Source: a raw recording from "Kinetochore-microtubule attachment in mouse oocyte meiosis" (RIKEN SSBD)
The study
The authors ask how kinetochore-microtubule attachment stability is regulated during meiosis I in mouse oocytes, including the role of Aurora B and C kinases.

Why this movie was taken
It is one of a set following Aurora B/C activity with a FRET sensor fused to histone H2B, which places it on chromosomes. The archive says 500 nM AZD1152, an Aurora kinase inhibitor, was added 1.5 h after nuclear envelope breakdown. The frame of addition and the stage at the first frame are not recorded, and the set may include untreated controls, so this oocyte's treatment is uncertain. Left: confocal fluorescence, maximum projection of 5 planes 5 µm apart; green is the shorter-wavelength (donor) channel, magenta the longer-wavelength (acceptor) channel. They are scaled separately, so hue is not a calibrated FRET ratio. Right: transmitted light, middle plane. 47 frames, about 5.03 min apart, 0 to 231.3 min; 0.119 µm per pixel, field 30 µm. Images are smoothed, gamma 0.8, fixed contrast; bleaching is uncorrected. Whole-field jumps are probably microscope re-centring. Coarse plane spacing and projection limit depth information.

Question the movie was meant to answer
Does the sensor signal on the chromosomes change over time, and does any change relate to inhibitor addition?

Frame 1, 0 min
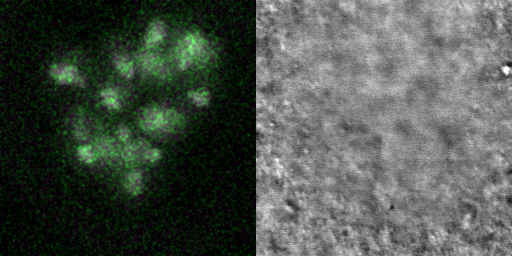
This mouse oocyte is in early meiosis I, probably in prometaphase, with the time since nuclear envelope breakdown unknown. Its condensed chromosomes, marked by the H2B-fused sensor, lie in roughly a dozen separate or overlapping clumps across about 21 µm, with no metaphase plate. A mouse oocyte carries 20 bivalents, paired homologous chromosomes held together by crossovers, so some clumps must contain several, or overlap in the projection. Transmitted light shows a smooth, granule-poor area around them with granular cytoplasm at its edges and no clear nuclear rim or nucleolus. A former nuclear region or a young microtubule mass that excludes organelles would both look like this, so one plane cannot say how long ago the envelope broke down.

Normally, microtubules assemble into a spindle, capture the kinetochores and pull homologues toward opposite poles. Aurora B and C phosphorylate kinetochore proteins, weakening attachments so that wrong ones can be released; stable attachments are needed to align and segregate the bivalents. The sensor reports the balance between Aurora kinases and opposing phosphatases at chromatin. In the widely used Aurora B design, phosphorylation lowers FRET, so inhibition should raise acceptor relative to donor emission. All the chromosomes now give a similar balance, a starting point but no absolute measure of activity. Whether this oocyte receives AZD1152 is unknown.

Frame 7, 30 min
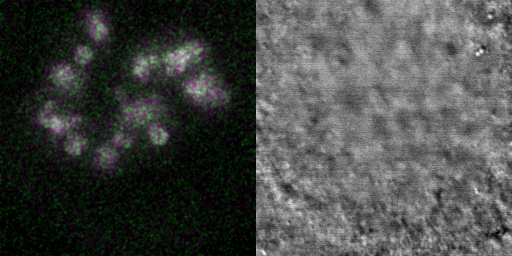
The bivalents are rearranging into a ring, while the sensor shifts strongly toward the acceptor. From about 10 min, clumps rearrange over several microns, and by 30 min many lie in an incomplete ring around a chromosome-poor space, with one diffuse group still inside it in projection; the overall span hardly grows, from about 22 to 23 µm. In mouse oocytes, a growing microtubule mass pushes bivalents to its surface before they form a belt around the spindle, so early prometaphase is the likely stage. Microtubules are unlabelled, however, and no metaphase plate is present.

Across all the chromosomes the acceptor-to-donor balance rises about 1.7-fold by 30 min, smoothly and fastest between 10 and 25 min. The donor falls by about 30% while the acceptor rises by about 20%. Donor bleaching could dim the donor but not brighten the acceptor, and three other oocytes of the set hold their balance within about 10% over the same time, so this looks like a real gain in FRET. With the usual sensor design it means less net Aurora B/C phosphorylation, through reduced kinase activity or more phosphatase activity. An inhibitor that had just been added and was spreading through the medium would fit this course, but the frames do not record the addition.

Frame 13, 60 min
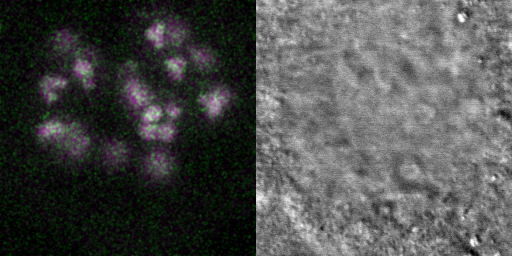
The bivalents keep moving and changing neighbours without congressing to a plate, as expected in prolonged prometaphase. The incomplete ring does not close into a belt. From 45 to 60 min several clumps gather into a close-packed column through its middle, while the large clumps on one flank loosen into smaller, separate bodies. The chromosomes still span about 22-24 µm, so this is rearrangement rather than overall spreading or gathering. A likely explanation is that a rounded microtubule mass still holds bivalents over its surface, with those on its near or far face projecting into the middle. Bivalents entering its interior would look the same. Kinetochores may be making mostly lateral or short-lived attachments, but neither they nor the microtubules are visible.

The sensor balance gains only about another 13%, mostly by 40 min, and then levels off at nearly twice its starting value. The donor has stopped falling, so bleaching is not driving this last rise. The shift therefore began with filming, reached half its size by about 20 min and nine-tenths by about 40 min: the course of one process approaching a plateau, such as kinase inhibition reaching its full extent.

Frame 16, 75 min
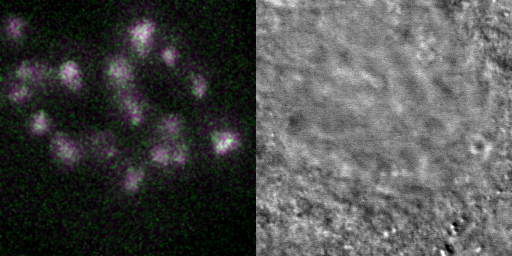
The bivalents spread apart as the central column breaks up, so the oocyte is still in prometaphase, with no move toward a plate. By 65 min the column has split into two groups. The upper group stays compact, then stretches, and by 75 min has opened into two bodies; the lower one also loosens. Outlying chromosomes on opposite flanks both travel steadily outward, and the chromosomes now span about 31 µm along their long axis, up from about 24 µm at 60 min. Chromosome-poor spaces lie on both sides of the remaining central bodies.

The likely cause is a microtubule mass that is growing or changing shape and carrying bivalents apart over its surface. Tilting of the array, or chromosomes moving in depth, could contribute. The break-up shows that the column was a transient association, not the beginning of congression.

The sensor balance stays on its raised plateau, so this rearrangement has no matching change in net Aurora B/C activity that this display can resolve.

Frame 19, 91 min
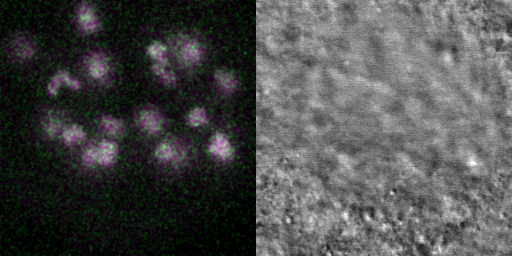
The bivalents have left the middle of the array, and the oocyte remains in prometaphase without a plate. The fastest change comes between 75 and 80 min, when the last of the central column disperses. By 85 min the chromosomes lie around a chromosome-poor band with loose groups on either side, and from then to 91 min most bodies keep their neighbours and shift only a micron or two. This is unlikely to be anaphase, because no aligned plate came before it and the groups are scattered. More likely, bivalents are again held at the surface of a microtubule mass, although rotation of that mass could also clear its middle in projection. Outward spreading has stopped: the overall span eases back from about 31 to 29 µm.

Some bodies now show their form: one is bent like a chevron and another is elongated and lobed, probably bivalents seen side-on. Such shapes alone do not prove that homologues are under tension.

The sensor balance reaches its highest level of the movie so far, about twice the starting value, but changes by only a few per cent in this interval. Net Aurora B/C phosphorylation therefore seems to stay low while the bivalents fail to align.

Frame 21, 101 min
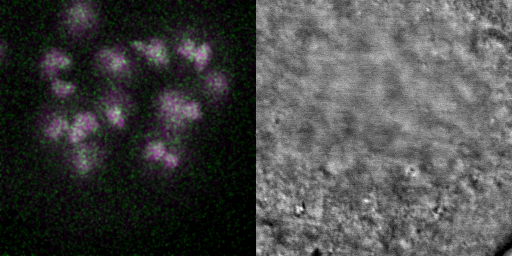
The oocyte remains in prometaphase: its bivalents still change partners and depth without converging on a plate. By 96 min, separate bodies on one side of the chromosome-poor band have come together into two elongated groups. By 101 min these groups have rearranged again, with one blurred cluster shifted into the band and a compact pair left several microns away. A new gap separates them from the chromosomes on the opposite flank. The band has therefore not matured into a stable spindle axis. Short-lived kinetochore attachments on a rotating or remodelling microtubule mass would explain this, although overlap in projection can mimic association. One outlying chromosome has nearly left the field, partly through whole-field drift, so the full span can no longer be measured.

The sensor balance stays at its raised level, with no second step. If filming had begun near envelope breakdown, AZD1152 would have been due about now, yet nothing marks an addition. The only candidate for its arrival is the early shift, which would place the start of filming about 1.5 h after breakdown; this remains an inference.

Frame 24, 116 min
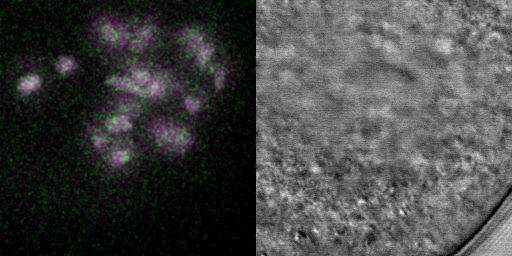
The oocyte stays in prometaphase, with some bivalents clustering near the middle of the array while others move away from it. By 111 min an elongated chromosome group has formed there, and by 116 min it is about 7 µm long, probably after a neighbouring cluster joined or overlapped it. Just beyond its end, two compact bodies lie about 2 µm apart at 111 min; five minutes later, what appears to be the same pair is about 5 µm apart and farther out. The other chromosomes do not follow, so field drift alone cannot explain this.

Probably these bodies are moving along microtubules without balanced attachments, though depth changes could contribute. They could be two bivalents or the separating halves of one; neither is established. Bivalents remain scattered on both sides of the central group, so it is not a metaphase plate.

The sensor balance shows no new step and stays near its raised level, so these movements occur while net Aurora B/C phosphorylation probably remains low.

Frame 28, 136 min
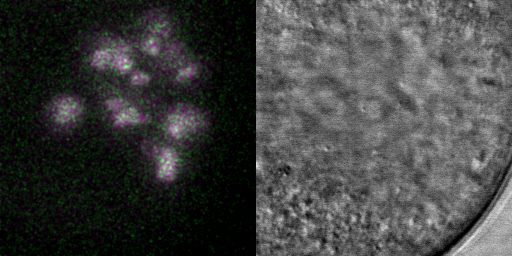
The oocyte remains in prometaphase: its central group breaks apart, and the outlying chromosomes come back toward the rest. By 121 min the group has split, and at 126 min the bodies form a ragged column. That column dissolves over the next ten minutes into fewer, larger clumps, still without a plate.

The two outlying bodies reach about 7 µm apart at 121 min. At 126 min only one is clearly isolated, about 10 µm from the nearest clump; it then has a close neighbour, and by 136 min a single rounder clump lies nearer the others. Identities are uncertain at this sampling, but this return weakens the idea of homologues separating. Reversible movement along microtubules, with attachments made and lost, is more likely, although overlap in depth could mimic joining.

The sensor balance shows no clear step. If filming began at or after envelope breakdown, any scheduled AZD1152 addition has already passed, and the only large shift remains the early one. Over the same period another oocyte of the set, whose balance never shifted, gathers its bivalents steadily toward one region instead of scattering and regrouping them.

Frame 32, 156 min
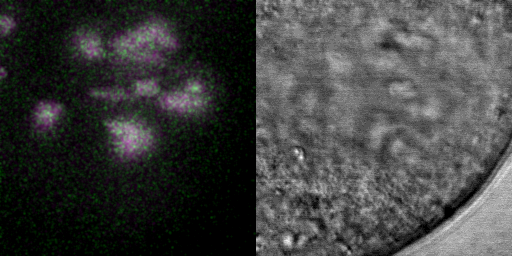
Some bivalents appear to be drawn out into thin strands, the first hint here of chromosomes under tension along a shared axis. At 141 min the large clumps open into smaller bodies. By 146 min two faint, nearly parallel strands, each about 5 µm long, run between chromosome groups on opposite flanks. Fainter strands remain at 151 min, and one lies end to end with a compact body at 156 min. Microtubules pulling homologous kinetochores toward opposite poles could stretch bivalents this way, but thin chromosomes seen partly out of focus, or smeared by motion during scanning, could look similar.

If there is tension, it is not producing congression. Three bodies on the flank nearest the granular cytoplasm gather into one clump by 156 min, while outliers sit at the field edge, partly through oocyte drift. Without a prior plate, these strands are not evidence of anaphase. This still looks like disordered prometaphase.

The sensor balance shows no clear step, so any stretching has no resolvable matching change in net Aurora B/C activity.

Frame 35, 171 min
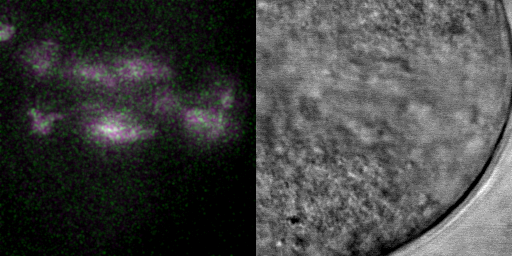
The chromosomes are becoming ordered along one shared axis, though not into a plate, as if the array beneath them has elongated. The upper groups, separate at 156 min, join by 171 min into a ragged row about 12 µm long. Opposite it, a round clump stretches from about 6 to 9 µm, mostly from 166 min. In transmitted light a granule-poor zone with faint streaks lies along the same axis, probably marking an unlabelled spindle. Bivalents strung along a spindle's length, instead of gathered at its equator, would suggest poor congression; overlap in depth could exaggerate the rows.

One end of the array has also neared the oocyte surface, from roughly 6 to 2 µm in projection. This could be early spindle migration or elongation toward the cortex, although oocyte rotation could contribute.

The central strand fades by 171 min without alignment following, so tension there remains unproven. The sensor balance shows no new step and stays near its raised level. Misalignment with abnormal kinetochore attachments is what losing Aurora B/C function does in mouse oocytes (PMC4534787), so low activity is a plausible cause, though not a demonstrated one.

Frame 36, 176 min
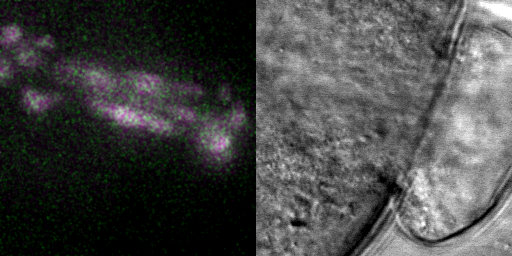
The oocyte appears to have entered anaphase and begun extruding a polar body without ever forming a clear metaphase plate. Within five minutes its surface bulges into a smooth lobe about 25 µm long. The cortex indents several microns on either side, while a cytoplasmic granule barely moves, so drift cannot explain the change. A line across the lobe's base is probably the cytokinetic furrow, though complete separation is not shown.

The chromosomes straddle this line in projection: one cluster lies in the lobe, others remain inside, and the lower clump has lengthened to about 10 µm. Spindle elongation and kinetochore pulling probably draw them apart, with some lagging in the cleavage plane. The strands and rows since 146 min may therefore have been early segregation, which I discounted.

In mouse oocytes, inhibiting Aurora B and C together overrides the spindle checkpoint (PMC3937256), which would permit division with misaligned chromosomes. The early, lasting FRET gain fits that, but treatment is not recorded. Untreated oocytes usually reach anaphase 7-9 h after envelope breakdown (PMC6168559); if filming began about 1.5 h after it, this division, at about 4.5 h, is early. The sensor balance shows no step at this moment.

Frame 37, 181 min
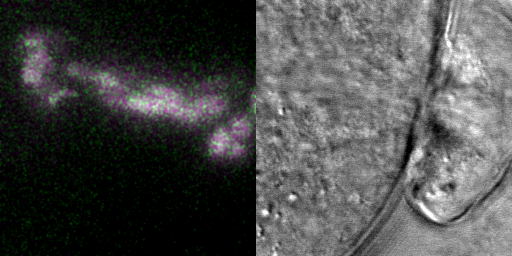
The oocyte's furrow seems to be closing around a spindle that still has chromosomes in its middle. The boundary at the base of the lobe has become a sharper, darker line, smoothly continuous with the oocyte's own surface, and the lobe is rounder and more granular, as expected when an actomyosin ring pinches off a polar body.

The chromosomes have sorted into three parts. The group deep in the oocyte gathers from scattered bodies into a column about 6 µm long, lying crosswise to the spindle axis, like a set collecting at a pole. A second clump stays in the lobe. Between them, the two parallel rows merge into one bar about 19 µm long that crosses the cleavage line in projection.

These are probably lagging or incompletely separated homologues, which could obstruct abscission. The single transmitted plane cannot show whether the bar passes through the furrow.

The bar, the deep group and the lobe's clump all give the same sensor balance within a few per cent, so there is no sign that Aurora B/C activity differs on the chromatin left in the middle.

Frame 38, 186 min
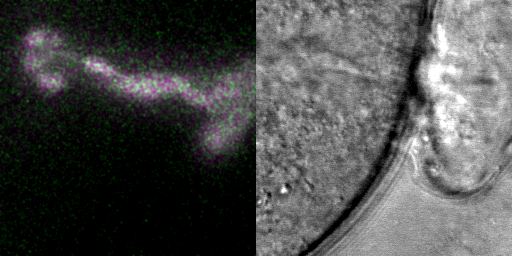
The oocyte is pinching off the polar body around a thin cord of chromatin that still links the two chromosome sets, so segregation is lagging behind cytokinesis. A wedge of space deepens between the oocyte surface and the lobe's flank, and the boundary at the lobe's base darkens, as expected of a contracting actomyosin furrow.

The bar narrows slightly, from about 2.7 to 2.4 µm, and still crosses this boundary in projection. Its outer end now runs into a broad, forked mass in the lobe, probably because chromosomes there have joined the polar body's set. The deep column curls into a hook, with a faint thread toward the bar. Unresolved homologue connections or lagging chromosomes lined up along the midzone could make such a cord; overlap in depth could make it look more continuous. Abscission is not shown.

The sensor balance shows no clear step and is the same along the cord as in the end sets, so nothing suggests a local return of Aurora B/C activity at the midzone chromatin.

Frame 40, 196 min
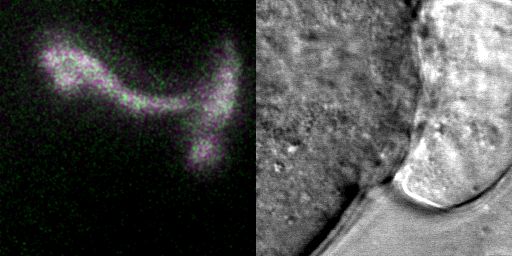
The oocyte is drawing its chromosomes into two end sets, but a thinning chromatin cord still joins them across the division plane. By 191 min the polar body's chromosomes gather into a band about 13 µm long, crosswise to the cord, while the deep hook merges with the cord's inner end. By 196 min the deep set is a compact clump and the cord has thinned to about 1.9 µm, nearly fading out inside the lobe, while a round body lies almost separate from the lobe's band. Lagging chromosomes are probably being pulled into the sets, leaving stretched or unresolved connections; a true break is not visible.

Cytokinesis has not clearly advanced. The wedge beside the lobe, which I took for a deepening furrow, fills by 191 min, and the lobe now presses broadly against the oocyte. It may be flattening beneath the zona, or the furrow may be relaxing, as trapped chromatin can cause in other cells.

The sensor balance shows no clear step.

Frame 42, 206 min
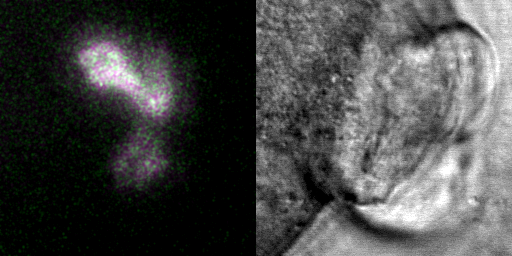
The oocyte's two chromosome sets seem to be collapsing back together, so segregation and polar body formation are probably failing. At 201 min the sets are still joined by a dimmer cord, and the round body reconnects with the lobe's band. The fast change follows: in projection the sets close from about 15 to 8 µm by 206 min, and the cord becomes a short, thick bar. The deep set now lies near the lobe's base, with a dim clump trailing from the bar's outer end.

The lobe also reorganises: darker granular material appears at its base at 201 min, and by 206 min the single sharp boundary has given way to several overlapping contours. A relaxing furrow and shortening spindle would let tethered chromatin recoil; in other mouse oocytes the protrusion recedes when the spindle collapses before extrusion is complete (PMC6168559). Rotation of the lobe toward the viewing axis could mimic much of this, and the chromatin's out-of-focus haze keeps that possible.

Mouse oocytes lacking Aurora B and C function start to extrude polar bodies and then retract them (PMC3937256). The sensor balance shows no step here, but it has stayed near the raised level reached early, which is compatible with that cause without proving it.

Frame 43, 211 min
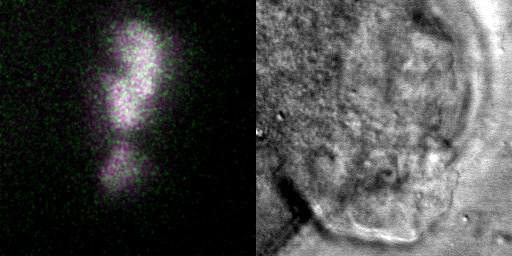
The oocyte's furrow now looks more clearly to be regressing, with the lobe merging back into the main cytoplasm. The overlapping contours at its base have largely faded, and similar granular cytoplasm runs into the lobe and fills the pale space that lay along its lower flank. The flanking indentations remain but sit farther apart, roughly 27 instead of 22 µm, as expected if a contractile ring is losing its grip. Rotation or a change of focal plane could also hide a boundary, so fusion is not proven.

The chromatin bar has reorganised into two thick bodies joined along one side, together about 13 µm long and bent, with the dim clump still apart beyond a narrow gap. The end sets are therefore no longer distinct, probably because tethered chromosomes are being turned and regrouped by a collapsing spindle. Projection could also make separate masses appear joined.

The sensor balance shows no clear step. It remains close to the raised level reached early, so this failure could reflect lasting loss of Aurora B/C activity, but it contains no new sign of it.

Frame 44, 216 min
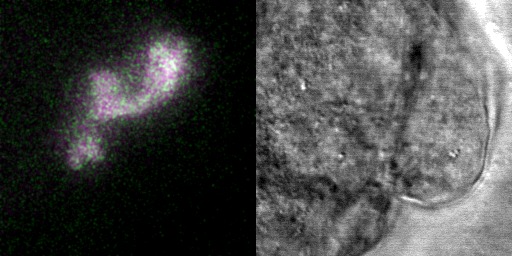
The oocyte still has a distinct polar-body lobe, and its chromosomes remain tethered in projection. A dark boundary again runs along the lobe's base, ending in a notch where the lobe meets the oocyte surface. Membrane at the base therefore persists at least in part, so furrow regression is incomplete, or the boundary had only left the imaged plane. The whole scene has turned and shifted within five minutes, which a single plane cannot separate from the furrow relaxing and contracting again.

The two bodies that lay side by side now sit about 8 µm apart, joined by a curved chromatin bridge roughly 2 µm thick. One straddles the lobe's boundary in projection; the other lies on the oocyte side, with the dim clump beyond it. The chain still spans only about 20 µm, as it did five minutes ago and well short of the 28 µm at 191 min, so the sets have turned and rearranged but have not been drawn apart again. Unresolved homologue connections or lagging chromosomes could form this bridge and hinder abscission, which is not shown.

The sensor balance shows no clear step.

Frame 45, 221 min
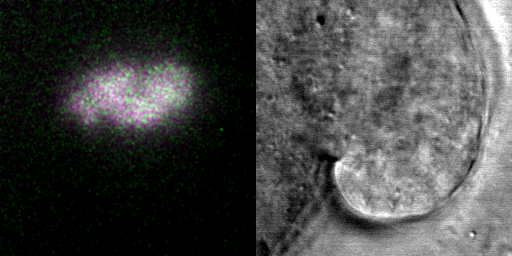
The oocyte's chromatin contracts, with no sign of its two sets being pulled apart. The bridge between the bodies thickens and shortens until they form one lobed mass about 15 µm long, and the dim clump beyond them joins its end, where the whole chain spanned about 20 µm. A weakening spindle probably lets the tethered chromosomes draw together. The mass is also blurrier, so tilt toward the viewing axis contributes, but tilt is unlikely to be the whole cause: two other oocytes of the set, which also divided without a plate, had drawn their chromatin from 20-25 µm down to 12-13 µm within about 15 min of their own greatest extension.

The lobe turns or changes shape too: its notch shifts about 9 µm, the lobe looks broader and overhangs the oocyte, and the dark boundary at its base is no longer visible. That boundary has now gone, returned and gone again, so one plane cannot fix the state of the furrow, but one continuous granular cytoplasm now fills oocyte and lobe here. Most of the chromatin overlies the lobe, though its depth is unknown.

The sensor balance shows no change beyond frame-to-frame noise.

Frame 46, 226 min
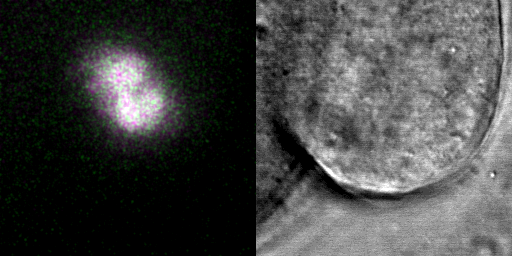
The oocyte's chromatin gathers further, from one lobed mass about 15 µm long into a compact, two-lobed body about 12 µm long, with no sign that its sets are being separated. The long axis also swings by roughly 50-60°, and the notch beside the lobe disappears, leaving a smoother outline edged by a broad dark band. Turning of the oocyte or lobe, which can foreshorten a chain and carry the notch out of the imaged plane, accounts for part of this. Further furrow regression with a collapsing spindle is the likelier main cause: another oocyte of the set lost a similar lobe within about 25 min and kept a smooth surface afterwards, its chromatin likewise left as one two-lobed body.

The two lobes are probably the still-connected chromosome masses, but neither can be assigned to the oocyte or polar body.

Both sensor channels look brighter as the chromatin becomes more concentrated or overlaps more. That is not a clear change in their balance, so it gives no evidence of altered Aurora B/C activity.

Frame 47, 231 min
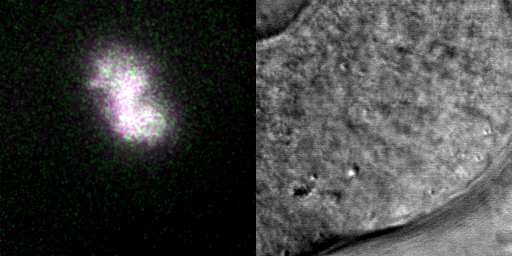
The oocyte's chromatin is still one connected mass at the end of the movie, so two separated meiotic sets are never demonstrated. The mass stays about 12-13 µm long and turns only slightly, but a deeper indentation on one flank makes its two lobes more distinct. Gathering has therefore stopped. Tethered chromosomes may be regrouping on a remnant spindle, though a small tilt could expose the same waist.

The rounded lobe gives way to broad granular cytoplasm with a gently curved edge. Movement or refocusing contributes, but no lobe, notch or furrow now lies near the chromatin in this plane. Two other oocytes of the set that divided without a plate also end with one dumbbell of chromatin beneath a smooth surface, so retraction of the polar body is the best reading. Mouse oocytes lacking Aurora B and C function retract polar bodies in this way (PMC3937256).

The sensor balance shows no clear step. Across the movie it nearly doubles within the first 40 min or so, then falls back by about 10% from its peak near 85 min. The early shift cannot be donor bleaching, because the acceptor rose as the donor fell. It fits inhibitor arriving as filming began, but the addition itself is not recorded.

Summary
In meiosis I, spindle microtubules capture the kinetochores of paired homologues (bivalents) and pull homologues apart. Aurora B/C lets wrong attachments release, while stable ones allow alignment. Here the H2B-anchored sensor shows condensed chromosomes at 0 min. They form an incomplete ring by 30 min, probably on a growing microtubule mass, spread to a span of about 31 µm at 75 min, then keep changing neighbours until about 136 min without forming a plate. Thin strands appear by 146 min and chromosome rows by 171 min, possibly the start of segregation. At 176 min a polar-body lobe has bulged out, with chromosomes on both sides of its base and between, so the oocyte probably entered anaphase with unaligned chromosomes. A chromatin cord crosses the division plane at 186-196 min. From 191 to 226 min the chromatin shortens from about 28 to 12 µm, turning and rearranging around 216 min without being drawn apart again, and ends as one two-lobed mass while the lobe is lost from view. Failed segregation and retraction of the polar body are likely; rotation and refocusing prevent proof.

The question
This movie answers partly. The sensor signal does change: its acceptor-to-donor balance nearly doubles across all chromosomes, starting in the first frames, half complete by about 20 min and nine-tenths by about 40 min. The donor falls by about a third while the acceptor rises by about a quarter, and the donor later recovers. Bleaching cannot produce that, and three other oocytes of the set hold their balance within about 10%, so this is probably a real FRET gain. With the usual sensor design it means less net Aurora B/C phosphorylation. The balance then holds, easing back about 10% after 85 min, with no step at anaphase. The brighter chromatin at 206 and 231 min reflects compaction or overlap, because both channels rise. The link to the inhibitor is plausible but not shown: the early shift fits AZD1152 arriving as filming began, but neither treatment nor addition frame is recorded. One other oocyte, with a steady balance, gathers its bivalents and has not divided by 231 min; two others, also steady, divide without a plate and fail. Those two may have been inhibited before filming, but separately scaled channels cannot show it. Background-subtracted raw ratios, the addition times and identified untreated controls are needed.

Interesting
1. The oocyte seems to begin division without a metaphase plate (171-176 min). Inhibiting Aurora B and C together overrides the spindle checkpoint in mouse oocytes (PMC3937256), and the early FRET gain makes this a good candidate. I am fairly confident of the missing plate, less of its cause. Imaging Mad2, securin destruction and microtubules, with and without AZD1152, would test it.

2. A chromatin cord about 2 µm thick spans the cleavage plane in projection (186-196 min). It could be unresolved homologue connections or lagging chromosomes in single file. I am moderately confident of its continuity. Finer z-sections, kinetochore labels and Rec8 cohesin staining would separate these.

3. The chromatin sets end as one mass (206-231 min), probably because the spindle collapsed and the polar body was retracted, as happens when Aurora B and C function is lost (PMC3937256) or a spindle collapses during extrusion (PMC6168559). I have moderate confidence: rotation could explain part of it, but two other oocytes of the set end the same way. Three-dimensional imaging of membrane, microtubules and chromosomes, then chromosome counts in oocyte and polar body, would show whether division failed.

